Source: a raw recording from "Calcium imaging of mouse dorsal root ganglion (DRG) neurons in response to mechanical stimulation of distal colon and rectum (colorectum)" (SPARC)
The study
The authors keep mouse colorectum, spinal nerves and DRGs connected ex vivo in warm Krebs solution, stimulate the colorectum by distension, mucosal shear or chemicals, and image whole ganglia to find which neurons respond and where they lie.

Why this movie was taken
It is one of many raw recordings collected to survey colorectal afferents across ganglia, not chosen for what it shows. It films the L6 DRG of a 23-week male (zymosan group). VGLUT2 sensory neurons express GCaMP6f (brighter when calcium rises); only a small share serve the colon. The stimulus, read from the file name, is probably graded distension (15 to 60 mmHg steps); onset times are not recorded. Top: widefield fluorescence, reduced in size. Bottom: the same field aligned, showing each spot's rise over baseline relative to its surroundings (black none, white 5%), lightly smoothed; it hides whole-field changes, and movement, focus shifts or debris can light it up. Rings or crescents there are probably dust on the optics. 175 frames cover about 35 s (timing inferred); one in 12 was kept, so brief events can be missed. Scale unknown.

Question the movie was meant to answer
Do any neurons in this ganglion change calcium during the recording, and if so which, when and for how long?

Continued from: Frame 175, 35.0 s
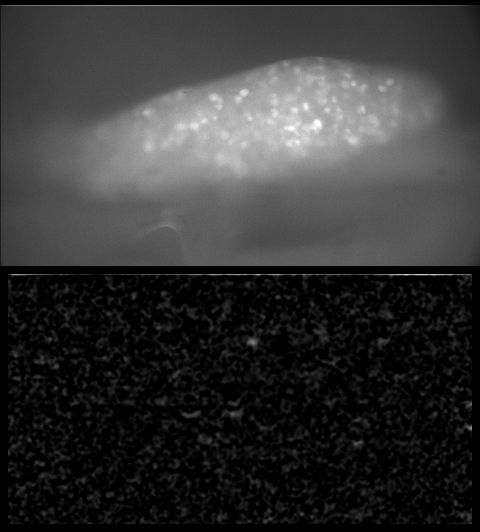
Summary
Colorectal stretch opens mechanically gated channels in sensory endings. Spikes reaching the DRG soma open calcium channels, GCaMP6f brightens, and clearance dims it. The ganglion is pulled aside four times, at about 5.6-10.6, 12.3-17.0, 18.7-23.6 and 25.2-30.2 s. These very probably mark the distension steps, which in this type of preparation are four, of 5 s each (15, 30, 45 and 60 mmHg; PMC6513768). An upper-central neuron brightens by about 3.5 to 4.5% with every one, adapting within the first and otherwise fading just after release. Its left neighbour gives brief 2 to 2.5% rises at 0.4, 6.4 and 13.9 s, then sustained rises of about 5% in the third episode and 9% in the fourth. It outlasts the last release by 5 s, with a rebound at 33.6 s. A blurred patch and a rightmost cell join at 19 s. A left-central soma brightens at 0.0 s, 10.5-13.3 s and perhaps 32.2 s.

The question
Largely answered. Two neurons change calcium: the upper-central cell (about 6.0-10.5, 12.5-18.5, 18.9-25.1 and 25.5-31.8 s) and its left neighbour (three brief rises, then 19.1 s to the end with a lull near 25.1 s). Their timing makes both probable colorectal afferents. Movement is an unlikely source. The upper-central signal does not grow with displacement, and after the second and third releases it takes about a second to fall by half, whereas dust and misaligned patches mostly change within 0.3 s. Both cells also respond in this ganglion's other distension recording. The left-central soma probably responds, but without a link to the displacements. The rightmost cell and blurred patches are uncertain. Pressure was not recorded, so thresholds cannot be given.

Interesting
1. The ganglion's displacement may serve as a hidden stimulus clock. It follows nearly the same schedule in the other distension recording, beginning about 5.4, 12.2, 18.5 and 25.1 s, and the upper-central cell responds to all four there too. A cell firing at every step fits a low-threshold or muscular-mucosal afferent. The same soma also brightens by 6 to 8% as the tissue begins to move in the shear recording, which hints at the second, but that tissue moves a lot. Confidence in the timing is high, in the class low. Record pressure, and block nerve conduction.

2. The left neighbour does not behave like a fixed pressure detector. Here it grows from brief rises to about 9% and then outlasts the stimulus. In the other distension recording it rises about 7% in the first episode and 3% in the second, then stays silent in the third and fourth. Fatigue, sensitisation or local bowel contraction could explain this; each is a guess. The blurred patch accompanies it in both recordings, so they may share a drive. Test with randomised, repeated pressure steps and rest intervals.

3. The left-central soma brightens here mostly while the ganglion rests, but in the other distension recording during the first displacement (near 6.6 and 8.3 s). It may fire spontaneously or serve another target. Confidence is low. Compare unstimulated recordings from zymosan and control mice.

